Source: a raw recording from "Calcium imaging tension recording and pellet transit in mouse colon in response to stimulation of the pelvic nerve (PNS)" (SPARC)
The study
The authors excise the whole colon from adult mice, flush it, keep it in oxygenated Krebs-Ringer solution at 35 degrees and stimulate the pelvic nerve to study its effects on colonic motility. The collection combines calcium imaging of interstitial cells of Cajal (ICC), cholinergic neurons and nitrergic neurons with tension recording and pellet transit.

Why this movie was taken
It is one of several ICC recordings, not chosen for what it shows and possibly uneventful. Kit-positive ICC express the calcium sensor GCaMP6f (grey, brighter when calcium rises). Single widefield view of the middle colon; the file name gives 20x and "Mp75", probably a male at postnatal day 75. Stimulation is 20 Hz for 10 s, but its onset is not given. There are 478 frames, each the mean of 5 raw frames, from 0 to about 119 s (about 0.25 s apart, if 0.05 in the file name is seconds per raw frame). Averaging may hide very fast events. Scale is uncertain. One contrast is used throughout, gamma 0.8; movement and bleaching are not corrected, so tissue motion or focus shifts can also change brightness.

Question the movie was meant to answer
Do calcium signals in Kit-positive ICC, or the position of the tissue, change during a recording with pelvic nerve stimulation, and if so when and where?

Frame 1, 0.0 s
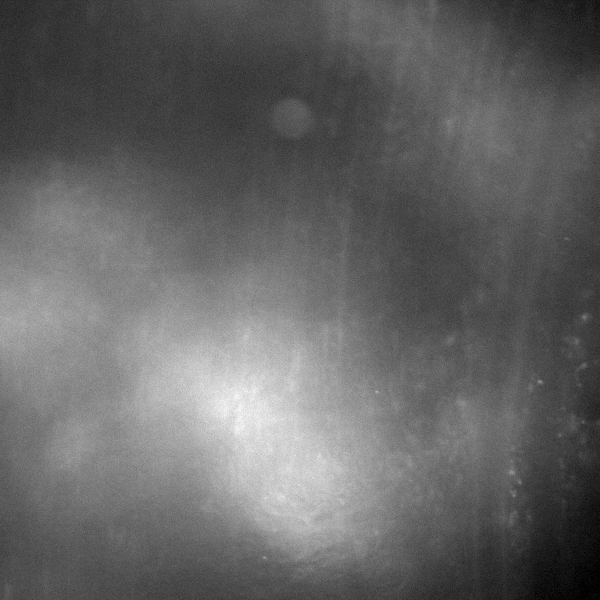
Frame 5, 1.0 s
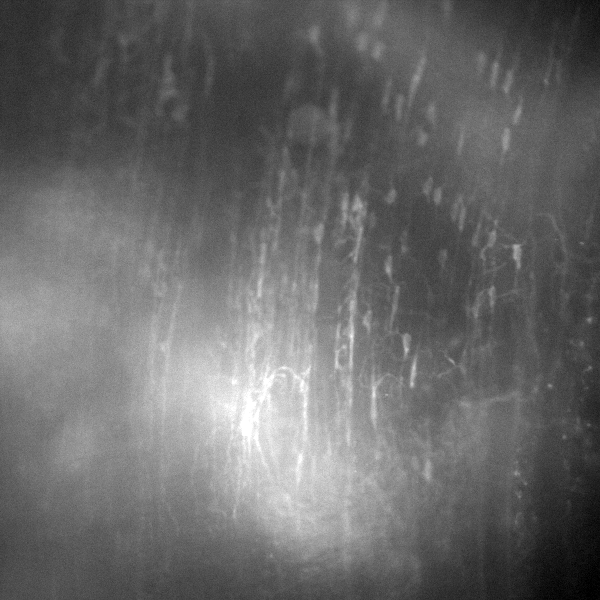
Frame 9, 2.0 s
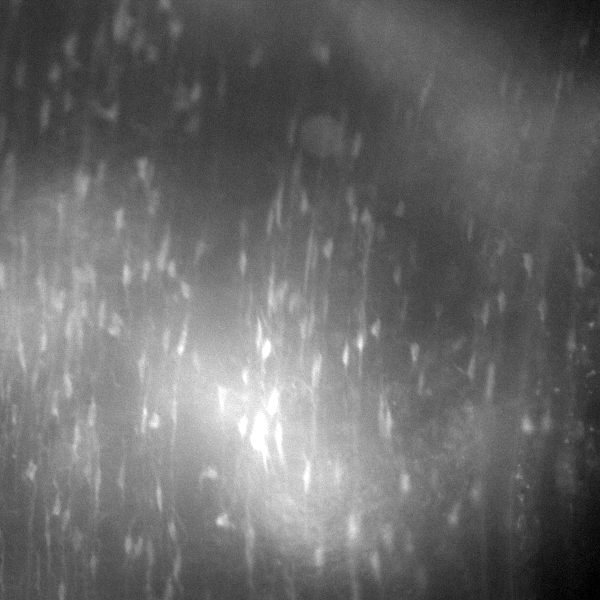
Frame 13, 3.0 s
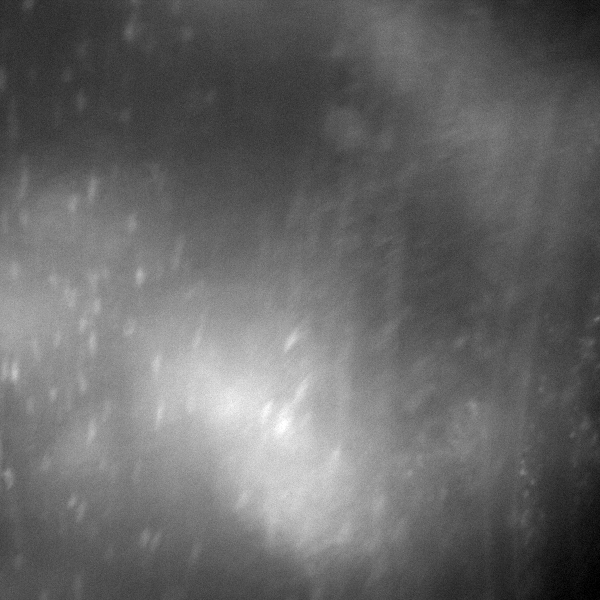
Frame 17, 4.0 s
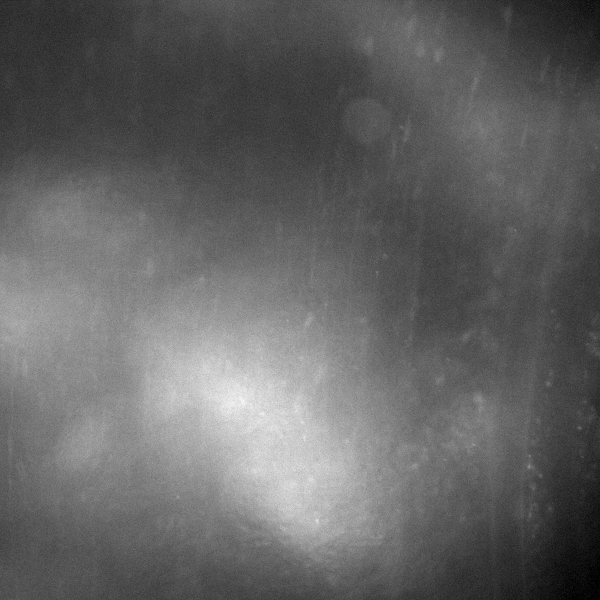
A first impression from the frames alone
Upper-right ICC fire an extra time after a leftward wave, just before the wave direction reverses, in two separate episodes. Seen: after the leftward first wave, strands and then faint spindle bodies reappear in the upper right at about 3.2 to 4.0 s, and the next wave (about 6 s) runs rightward from the left. After the leftward wave of about 112 to 114 s, the upper-right cells light again near 116 s, and the next wave (118 s) starts in the upper left and reaches them by 119 s. The same region therefore appears to fire at intervals of about 3 s while the field as a whole keeps about 4 s. Inference: this could be a returning echo (a small re-entry loop), a second focus with a faster period, or a front from outside the field. An extra local discharge could leave these cells less ready to lead, which would hand the next cycle to the other side and explain the reversals at a steady mean rate. The first episode is the weaker one because blur was clearing as the cells appeared.

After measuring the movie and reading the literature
One patch of gut cells, fired by two waves
In a living mouse colon, about half of the pacemaker cells followed in one patch (30 of 68) fired a second time about three seconds after a wave from the right, apparently because another wave from the left ran on into them; lower in the same view only 4 of 82 cells did so.

First, what failed. The early episode is weak: 3 of 25 unselected upper-right cells pass the null. The repeat in 22_0516 is 4 of 51. Aligning the late event on static texture instead of on lit cells removes most of its count. The link between extra firing and reversal cannot be tested statistically with two episodes, and the examples speak against it.

What remains is one late event. Interstitial cells of Cajal in this colon fire in waves about 4 s apart. Around 113 s a wave from the right fires the right half of the field. At 114 s, before any second firing there, a front appears at the upper-left edge and runs right. In the lower field the fronts meet and end: 4 of 82 first-wave cells fire again. Higher up, 30 of 68 do, about 3 s after their first firing. These cells were chosen from the first wave only, with a null from empty positions. An unlit-window control gave 0 of 31 in the upper part and 5 of 37 in the middle part. Ten of 11 hand-picked traces show two separate peaks, though these were chosen with sight of the second lighting.

Second onsets tend to be later further right, as expected of an arriving wave, and the crossing is probably slower than on the left; one of four fits does not exclude zero slope. So the extra firing looks like the new wave itself, not a discharge that hands over the lead. The left side keeps its 4.2 s rhythm. A short local interval at 95-98 s lies between waves with the same leader.

Why one part blocks and another passes is untested. Partial recovery is a fair guess: published slow waves are refractory for half a cycle and fully advanced from about 0.7, and 3 s is about that here. Near-simultaneous fronts at 97.5-98 s merged without visible refiring, a single contrast. Re-entry outside the field is possible. Stimulus onset is unknown.

Averaging five raw frames blurs onsets but cannot create a second peak 3 s later. Maximum projections could disguise neighbours as the same cell, which is why the alignment conflict matters. The clip ends during the third firing.

Collision, block, ectopic firing and re-entry are known from gut mapping and models (PMC5775268); waves at this rate are known in mouse colon ICC (PMC7806270). The record reports no results. Left as new is a cell-level view of both outcomes in one pair of fronts, in one event. A wider field, faster frames and paired pacing would test it.

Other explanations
1. Re-entry: the right front turns and returns along the top. Against: the left front starts at the far upper-left edge while the middle is dark, and the left keeps about 4.2 s. A loop outside the field cannot be tested. Late about 15%, early 25%.
2. Independent local focus. Against: left-to-right order of second onsets in three of four fits. Late 8%, early 25%.
3. Motion or focus change. Against: cells invisible in sharp frames 471-474 and 19-24, unlit-window controls 0 of 31 (late) and 0 of 25 (early); for it: 5 of 37 in the mid-right control. Late 5%, early 20% because blur precedes it.
4. Neighbouring, not identical, cells. For it: the static-texture alignment removes most of the count. Against: overlays and lit-pattern match, and only the upper region gains from the same kind of alignment. Late 7%, early 5%.
5. Extra firing causes the reversal. Against: order of events at 114 s; a 2.7 s upper-right interval at 95.3-98.0 s between waves with the same left lead; no reversal in 22_0516. About 5%. No statistical test was possible: only two episodes.
6. Nerve stimulation: untestable, onset unknown.

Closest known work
Nearest opened: PMC5775268 (passages read), a review of gut electrical mapping and models: collision, ectopic activation, conduction block and re-entry, sometimes in one episode, and model re-entry depending on timing in the refractory tail. Same kinds of event; differs in method, organ and scale.
PMC7806270 (passages read): Kit-GCaMP6f submucosal ICC of mouse colon, waves at 14.9 per min (about 4 s). Same sensor and rhythm; no collision or repeat firing in the passages read.
PMC4740389 (passages read): coupled-oscillator model with dislocations, V-waves and zigzag reversals in mouse small intestine; cites rabbit slow waves as refractory for half a cycle and fully advanced from about 0.7. Fits a 3 s refiring; different organ and method.
PMC7494877 (abstract only): frequency steps and dislocations in small intestine.
PMC11937701 (abstract only): neurons, not ICC.
Left as new: the cell-resolved view in mouse colon, in one event.

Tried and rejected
Cumulative whole-movie block correlation drifts over the 33-63 s displacement and was not used for cell identity. The automatic traces of checks lack local realignment and were used for wave order only. Static-texture alignment gave a contrary count and is reported. My first estimate of a 4- to 6-fold slower crossing came from coarse timing and is withdrawn. Tile intervals mix motion with firing at 33-63 s. Many peaks listed in a check are duplicates from flat maxima; a check replaces them with distinct cells. Raw data: frames are means of 5, so each lighting is timed to about 0.25 s; averaging can blur onsets and speed but cannot make a second peak 3 s later. The projections used for matching (maxima over 3-7 frames) could make neighbours look identical, so traces and controls were used too. The clip ends at 119 s, just as the third firing begins, so what follows the late event is unseen. Brightness is display grey, gamma 0.8.

